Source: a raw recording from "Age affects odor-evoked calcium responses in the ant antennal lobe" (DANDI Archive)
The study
The authors image odour-evoked calcium signals in the antennal lobe of living clonal raider ants (Ooceraea biroi) and ask whether odour coding differs between young, nurse-like ants (about two weeks old) and older, forager-like ants (about two months). Ants received five general odorants, two alarm pheromones or paraffin oil solvent.

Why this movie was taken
It is one trial of many in that collection, not chosen for what it shows. A 20-day-old worker (clonal line B; ie1-DsRed, ObirOrco-QF2, 15xQUAS-GCaMP6s) was given 48% 4-methyl-3-heptanone, an alarm pheromone, triggered from 2.4 to 7.4 s. GCaMP6s reports calcium in Orco-positive olfactory sensory axons in the glomeruli. Right lobe; up is lateral, right is anterior. Top row: mean of 4 planes, 25-70 µm deep; bottom: 4 planes, 85-130 µm. Left: fluorescence, with separate contrast per row. Right: dF/F against the first 3 volumes (dark grey no change, brighter a rise, black a fall). 40 volumes, 1.21 s apart, 0-47.18 s; 0.385 µm per pixel. Only 8 of 33 planes are used, so some glomeruli are missed. Planes are aligned in x and y only; depth shifts can cause flicker or mottling, and bleaching can cause slow dimming.

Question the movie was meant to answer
Does calcium in the antennal lobe change around this odour pulse, and if so where, when and for how long?

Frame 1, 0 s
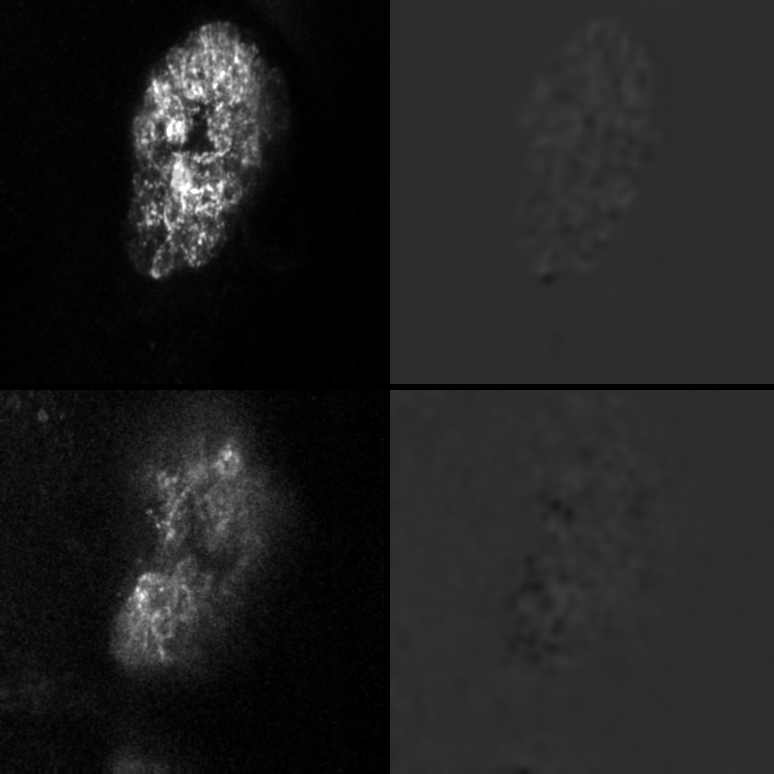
The right antennal lobe is at rest, before the odour, with its olfactory axons holding only baseline calcium. Each Orco-positive neuron sends an axon from the antenna into the lobe. In ants, neurons expressing the same receptor generally converge on one glomerulus, where they contact local interneurons and projection neurons that carry the message deeper into the brain. An odorant opens receptor-Orco channels, spikes invade the terminals, and calcium entering there brightens GCaMP6s. The signal therefore reports sensory input rather than the lobe's output.

Resting GCaMP6s already outlines the packed, grainy terminals in the shallow planes. They surround an unlabelled gap, probably neuropil or tract without Orco axons. Deeper, labelled terminals form a denser medial-posterior cluster and a sparser lateral group with fibre-like strands. Brighter glomeruli may hold more axons, more indicator or more resting calcium, so brightness alone does not show activity.

The dF/F map is nearly flat at both depths, with no glomerulus-sized rise. Its faint mottling, and the small dark spot at the medial edge, probably reflect slight movement. This volume also belongs to the baseline, which favours flatness. The alarm pheromone will test which terminals respond; earlier ant work found that such pheromones activate only a few glomeruli.

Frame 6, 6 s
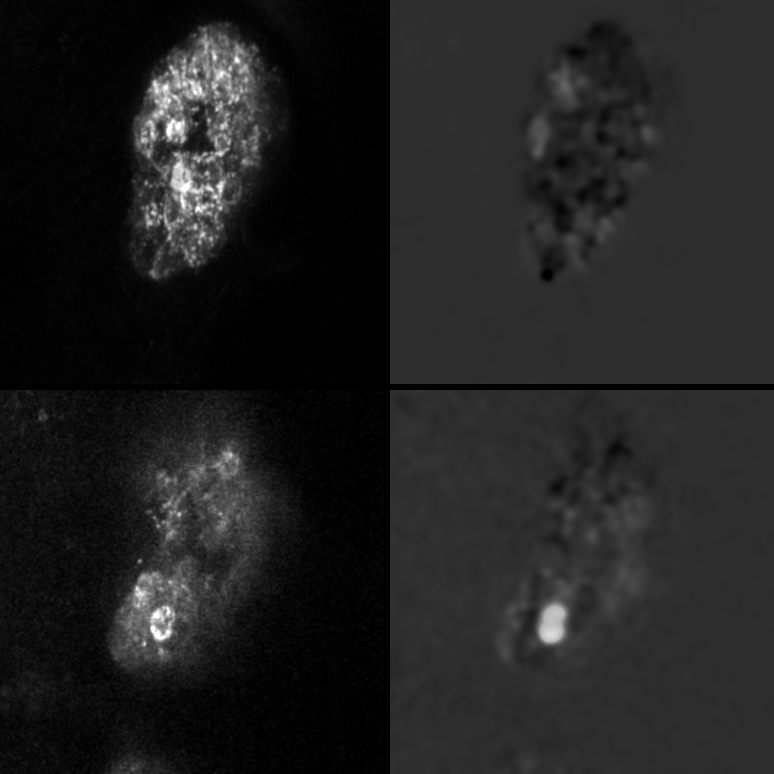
The alarm pheromone has now recruited a very small set of olfactory axons, mainly in the deep medial-posterior cluster. Their terminals, indistinct at rest, fill with calcium and stand out as a compact ring. The rise is absent at about 3.6 s, clear at 4.8 s and stronger at 6 s, while the odour is still on. The lag after the trigger is probably mostly odour travel to the antenna, plus GCaMP6s rise time. In honeybees, receptor axons end mainly in a glomerulus's outer shell, which could explain the ring. Its two-lobed dF/F suggests either one glomerulus or two touching.

In the shallow planes, two weak patches at the posterior and posterolateral margin brighten at 4.8 and 6 s, possibly minor responders. The widespread dark mottling there began before the strong response, so a depth shift explains it better than inhibition of the terminals. So far, the sparse pattern fits the earlier ant work.

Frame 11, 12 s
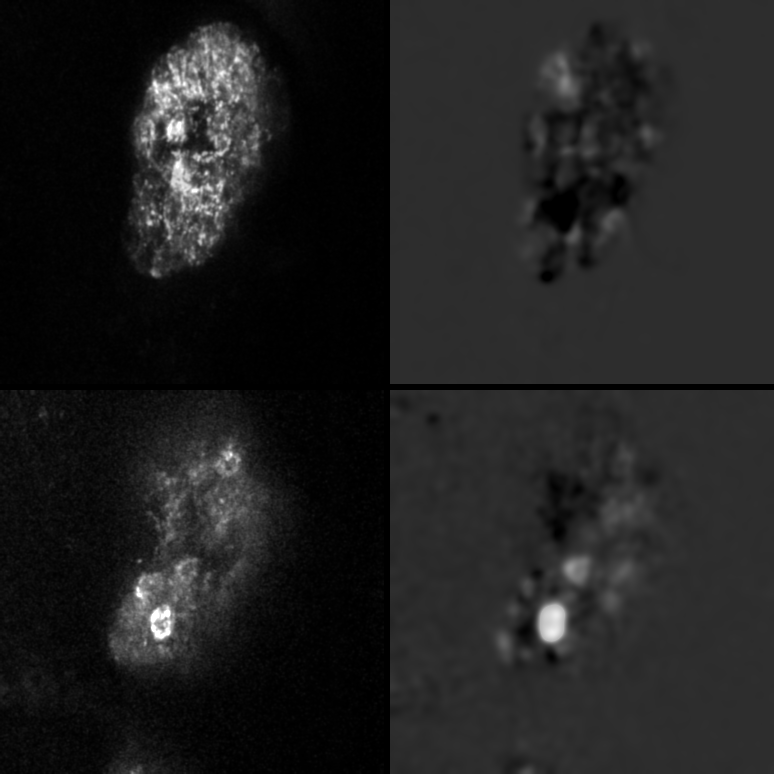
The axons of the main responding glomerulus stay loaded with calcium after the alarm pheromone ends at 7.4 s, but they have already passed their peak. Their dF/F is highest at about 10 s and has lost roughly a fifth by 12 s, while the ring still shines. The late peak probably reflects odour still reaching the receptors plus the slow rise of GCaMP6s. GCaMP6s also decays slowly, but nearly five seconds of strong signal probably needs continued receptor firing too, perhaps because concentrated odour lingers around the antenna. The two dF/F lobes merge into one oval by about 7 s and the terminals form one closed shell, which favours a single glomerulus.

A second, weaker spot emerges just lateral and slightly anterior to it, distinct by about 8.5 s and near its maximum, roughly +40%, at 10-12 s. It is probably a less sensitive or slower glomerulus. Fainter, diffuse brightening in the anterior deep lobe peaks at about 10 s near +20%, then partly fades. Its timing follows the main response, so it is probably odour-evoked too, from weakly driven axons or glow from glomeruli outside the planes.

In the shallow planes, the posterolateral patch follows a similar course, peaking at 8-10 s, which makes it a likelier minor responder. A medial dark area has expanded since about 5 s; as terminal outlines there change too, a depth shift explains it better than inhibition.

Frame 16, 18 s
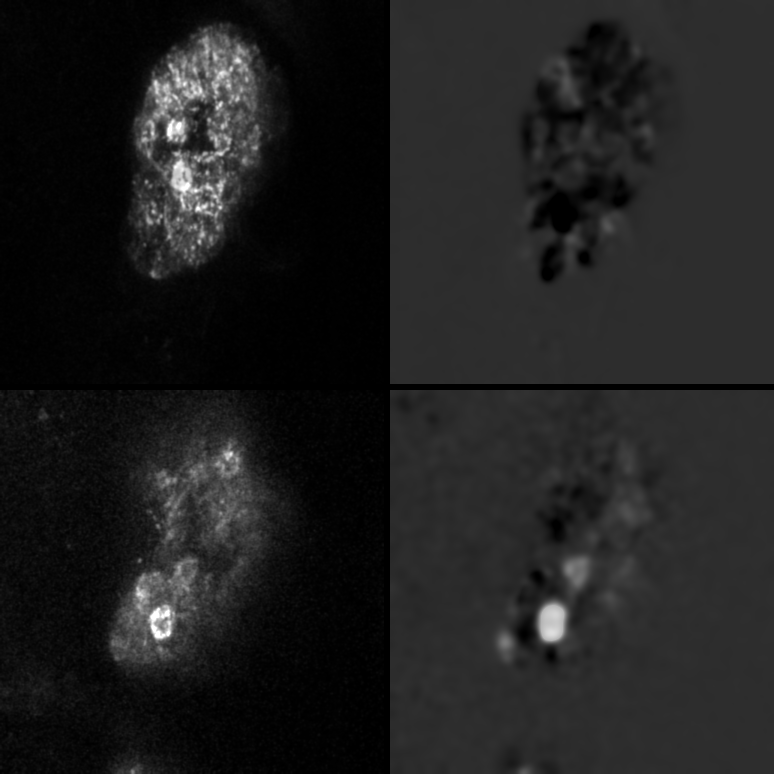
The axons of the main glomerulus still hold high calcium at 18 s, more than ten seconds after the alarm pheromone pulse, but they are slowly losing it. Their terminal ring remains bright around a darker core, and its dF/F has eased to about two-thirds of its peak. GCaMP6s alone should have lost most of its signal by now, so this strengthens the case for ongoing but declining receptor input, probably from pheromone retained around or in the antenna. Slow calcium clearance from the terminals could add to it. In another ant of this collection, a lobe-wide response to isopropanol also faded over tens of seconds, so such a slow tail is not peculiar to the alarm pheromone.

The weaker neighbour also persists with only small fluctuations, which makes a sustained response more likely than a passing movement. A faint patch at the posterior edge of the deep cluster, present since about 6-7 s, becomes more compact without fading; it could be a slow weak response or drifting tissue.

The diffuse anterior signal weakens. In the shallow planes the posterolateral patch fades, as expected of a minor responder. Lobe-wide darkening spreads slowly and similarly in ants given other odours, so bleaching probably explains much of it, while the reshaped terminal outlines beside the unlabelled gap point to a depth shift as well. Neither suggests inhibition.

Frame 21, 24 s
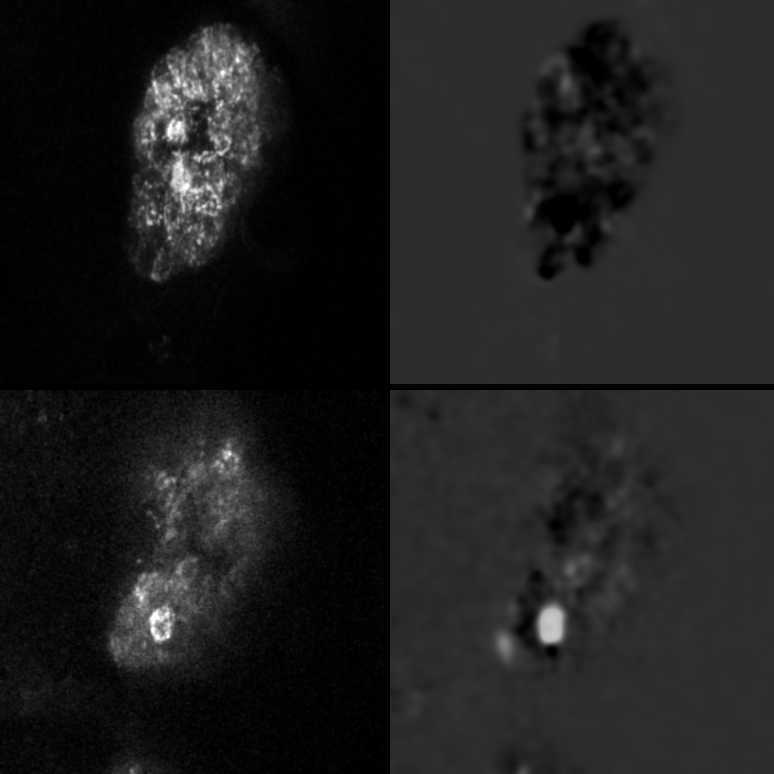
The axons of the main responding glomerulus remain loaded with calcium almost 17 s after the alarm pheromone ended, yet their level keeps sliding. The main terminal ring is still the brightest deep structure, while its dF/F has drifted down to just over half of its peak. This gradual slope, without a sudden drop, fits receptor drive easing as lingering pheromone clears, though slow calcium removal would look similar and bleaching adds a little.

The weaker neighbour's signal is fading too. It drops by about 22 s, partly recovers at 23 s and weakens again at 24 s, as its terminal outline blurs. A less sensitive glomerulus could lose its drive first as odour clears, but calcium decay alone should be smoother, so depth movement probably contributes.

The posterior-edge patch persists and elongates, without a decay like the neighbour's, which leans toward tissue drift. In the shallow planes the posterolateral patch has almost returned to baseline. A bright ring beside the unlabelled gap becomes a filled wedge and darkening spreads, suggesting a changed depth on top of bleaching rather than inhibition.

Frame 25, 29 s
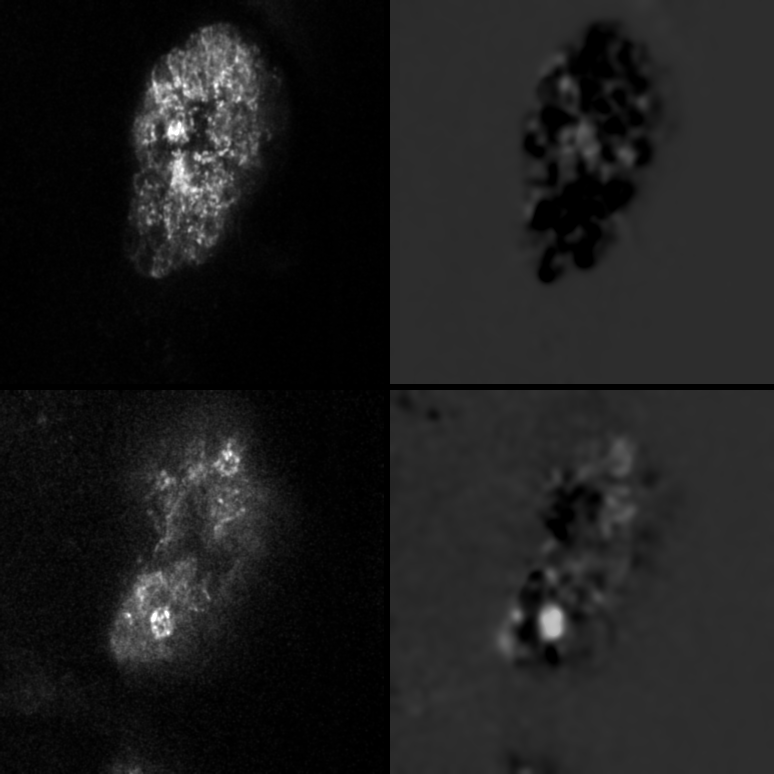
The main glomerulus still holds raised calcium almost 22 s after the alarm pheromone ended, but it is clearly recovering: its dF/F is now about two-fifths of its peak. The strong patch contracts from a tall oval to a shorter, narrower one, with the fastest change at 28-29 s, while the terminal ring stays bright around its dark core. Falling calcium dims the edges of the patch first, probably because lingering odour is clearing. The steeper step at 28-29 s may include a small change of depth through the glomerulus, but the fall has been under way since about 10 s, so drift alone cannot explain it.

The weaker neighbour has broken up into mottling, its signal nearly back to baseline. New weak patches appear in the anterolateral deep lobe from about 27 s, together with sharper ring-like terminal outlines there. A small spot beside the posterior-edge patch, present from 25 s, lies against darkened tissue. These late changes fit terminals moving into the imaged planes better than delayed recruitment. Shallow darkening spreads and merges medially as the terminals dim, probably from bleaching plus depth drift.

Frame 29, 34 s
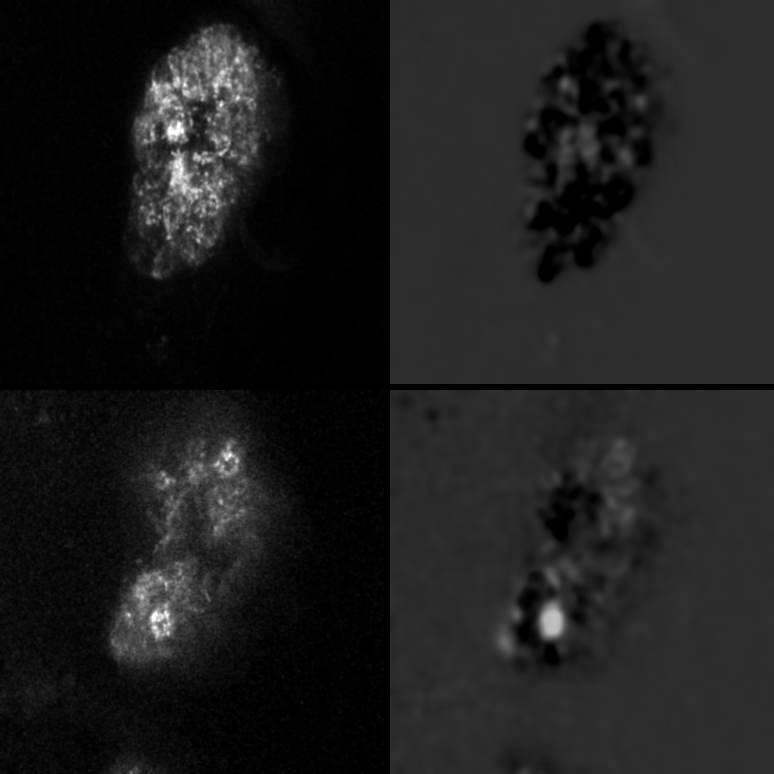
The axons of the main responding glomerulus keep their calcium raised nearly 27 s after the alarm pheromone ended, at a level a little over a third of its peak. Their dF/F slips further to 33 s and then rebounds at 34 s, so there is little net loss across these volumes. The rebound comes without a new odour pulse, and a small depth shift through the shell probably causes it, riding on the slow recovery. The dark spot along its medial border fits such a displacement. Weak lingering pheromone could still be driving the receptors, or the terminals could be clearing calcium slowly.

In the anterolateral deep lobe, the weak dF/F takes on a ring shape matching the terminal shell of one glomerulus, then dims by 34 s. With no new odour, drift through that shell remains likelier than delayed recruitment. The shallow terminals change little, their darkening persisting without a new response.

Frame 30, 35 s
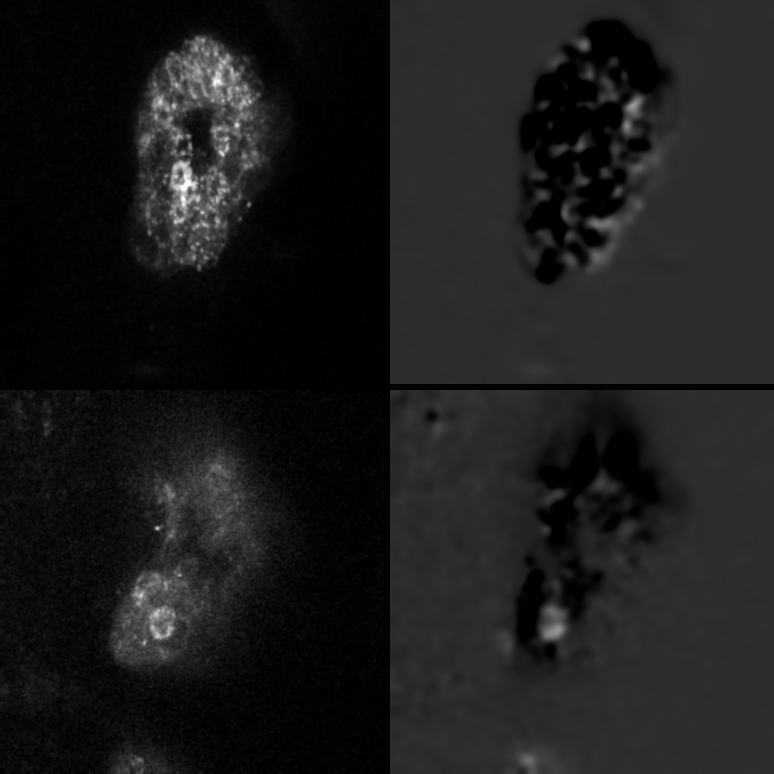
The brain has probably jolted in depth within this single 1.2 s step, so the abrupt change is not a new odour response. Terminals at both depths are replaced together: the shallow lobe shows a wider unlabelled gap with a ring-shaped glomerulus beside it, while the ringed glomerulus in the anterolateral deep lobe disappears. Synchronised inhibition would dim terminals but not redraw their anatomy, so the broad darkening is mostly mismatch with the baseline. A muscle or gut movement, or a shift in haemolymph pressure, could have pushed the brain; whether the planes now cut deeper or shallower tissue cannot be told from these planes.

The main glomerulus is still recognisable, its terminal shell now a dimmer, wider ring around a clear core. Its dF/F falls by more than half in this one step and looks uneven and two-lobed, fitting one shell cut at another level. It remains positive almost 28 s after the pheromone ended, and so sudden a drop stands apart from the slow recovery before it and cannot be read as calcium loss.

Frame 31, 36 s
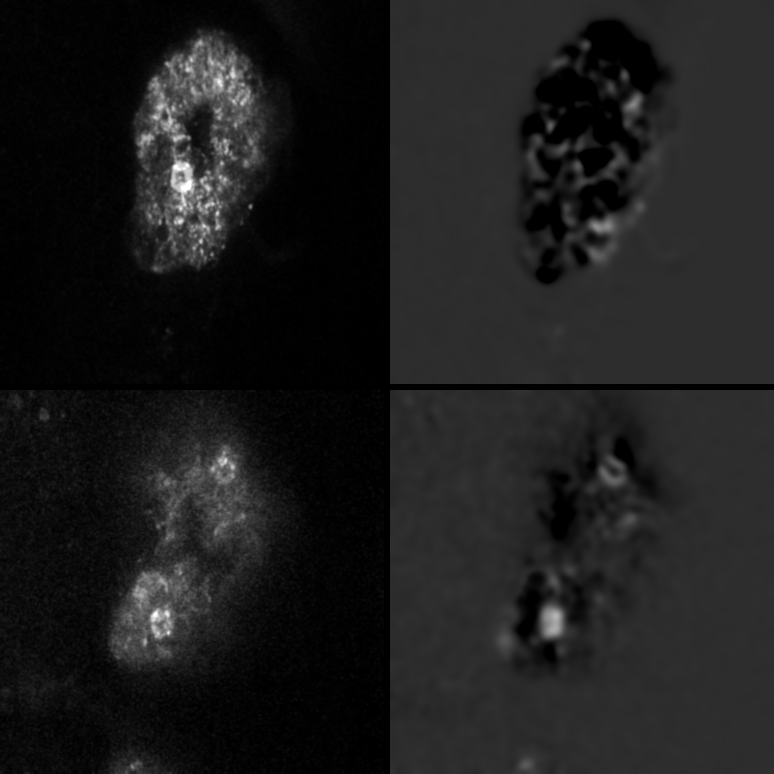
The brain appears to be springing partly back toward its earlier depth, which supports a transient displacement at 35 s. In the anterolateral deep lobe the ringed glomerulus returns within one volume, and much of the surrounding darkening lifts. Terminals truly silenced by inhibition could recover calcium, but their missing anatomy would not reappear this way. The ring-shaped dF/F there probably marks a terminal shell displaced relative to baseline, as before, rather than new recruitment.

The main glomerulus tightens into a smaller, brighter ring, and its dF/F becomes stronger and more compact. Its axons therefore probably kept raised calcium through the jolt, almost 29 s after the alarm pheromone ended. The response is about a quarter of its peak and still below its level just before the jolt; incomplete realignment and continued slow decline could both contribute.

The shallow lobe has not fully returned: its darkening persists, and the glomerulus beside the narrowing unlabelled gap stays bright without a matching strong dF/F rise.

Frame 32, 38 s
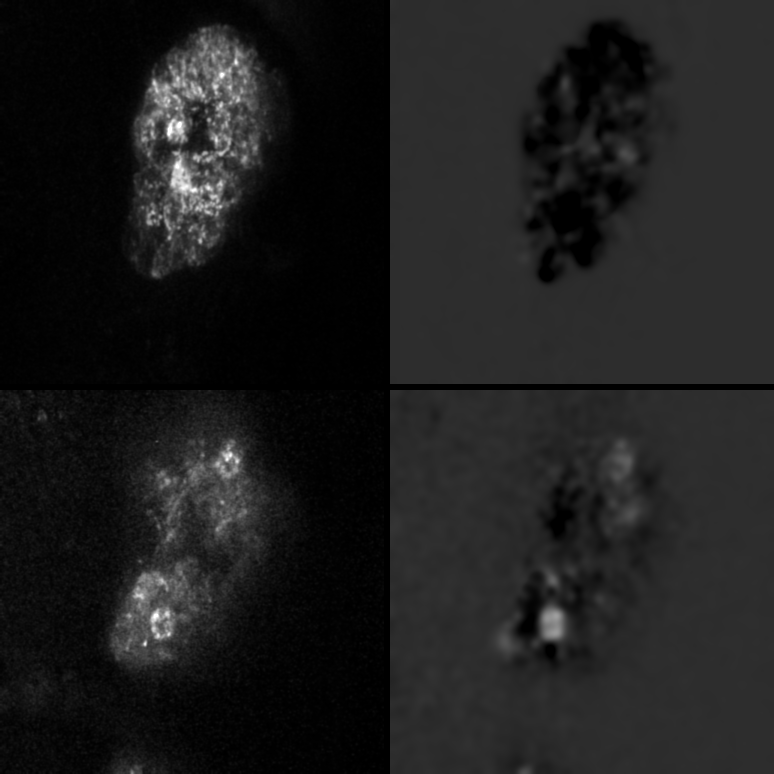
The brain now seems to have settled most of the way back from its jolt, with the shallow lobe catching up with the deep lobe. Beside the unlabelled gap, the ring-shaped glomerulus gives way to the filled wedge of terminals seen before the jolt, and a second bright cluster appears just lateral to it. The brief medial-anterior dF/F rise seen there at 36 s has gone dark, so it was displaced anatomy rather than new olfactory input.

The main glomerulus keeps its terminal shell and a compact positive dF/F about 30 s after the alarm pheromone ended, so its axons probably still hold raised calcium. With the deep anatomy almost fully restored, its dF/F is nonetheless lower than just before the jolt and has a duller centre. Calcium has therefore probably continued its slow decline through the jolt, although slight residual misalignment could contribute.

The anterolateral glomerulus's dF/F ring softens into a weak patch, as expected from a further shift through its shell.

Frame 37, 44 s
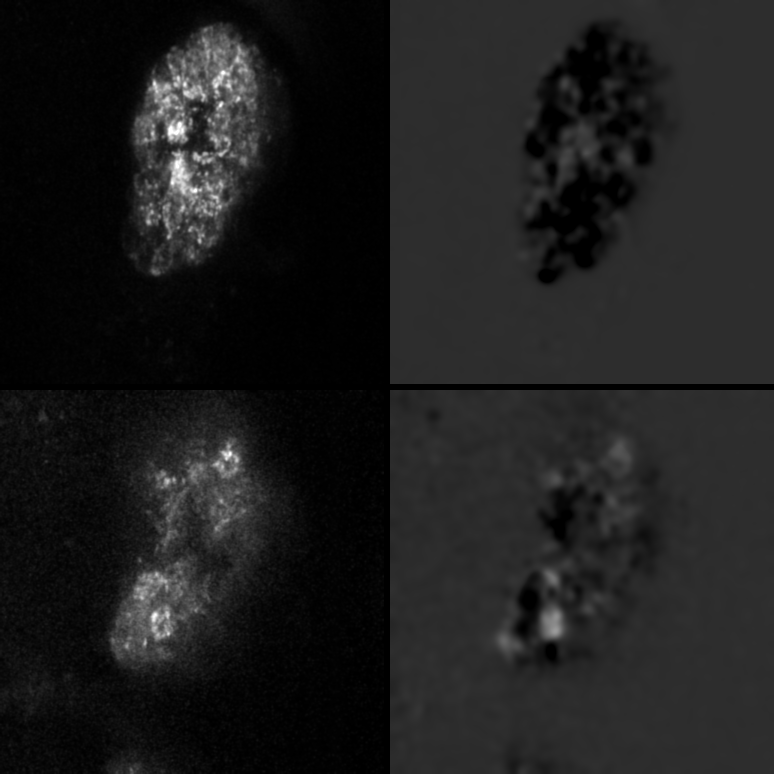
The axons of the main responding glomerulus are probably still losing calcium slowly, though they stay above baseline about 36 s after the alarm pheromone ended. Their dF/F eases from 39 s to a low at 42 s, with a slight rebound at 44 s, and now stands at about a fifth of its peak. This continues the decline under way since about 10 s, as expected if the last pheromone is clearing from around the antenna and receptor firing is easing. Bleaching is too small to explain so large a fall, and the surrounding deep anatomy holds steady here. The terminal shell also shrinks and loses definition, however, so slight drift may exaggerate the last part of it.

The anterolateral glomerulus's weak signal falls at 39 s, returns by 40 s and fades again at 44 s, while its terminal ring closes into a filled cluster. That irregular flicker, with changing anatomy, fits small depth movements better than renewed input. The shallow lobe stays darkened without a new response, as expected from bleaching plus drift.

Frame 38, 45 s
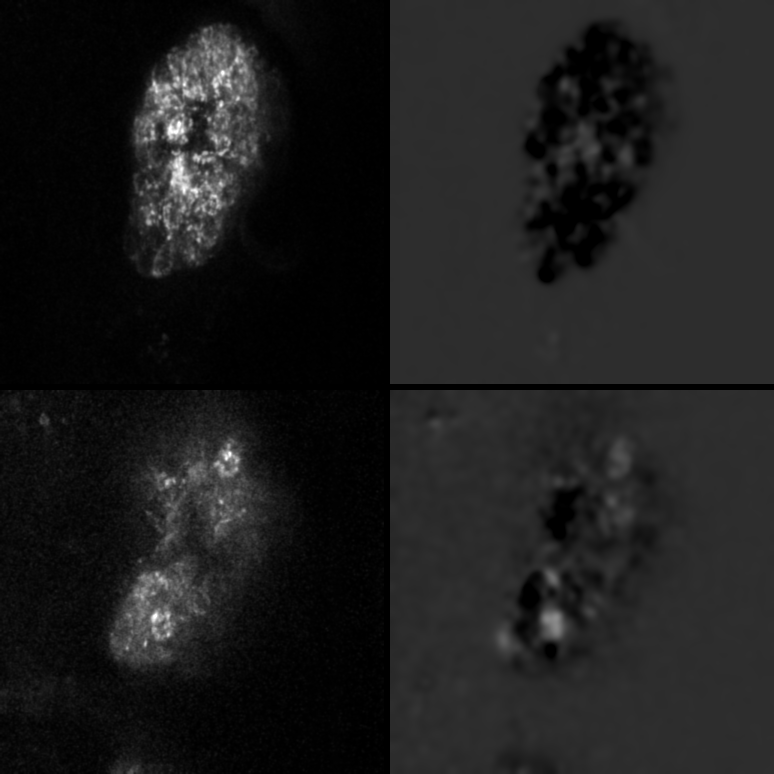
The main responding glomerulus keeps some of its raised calcium about 38 s after the alarm pheromone ended. Its terminal shell still surrounds a darker core, and its dF/F patch is slightly shorter and weaker than at 44 s, within the small flicker of recent volumes and in line with its slow decline. The axons may still be receiving weak drive from lingering odour, or may be clearing the last of their calcium; recovery is well advanced but not complete.

The anterolateral glomerulus's terminals reopen into a ring while their weak dF/F barely changes. Such quick reshaping without a matching calcium change supports small depth movements rather than new input. The posterior-edge patch narrows and fades slightly, within its earlier flicker. Shallow terminals stay darkened relative to baseline but keep their anatomy, apart from a small ring becoming clearer at the posterior-medial tip without a dF/F rise, so no late glomerulus has been recruited there.

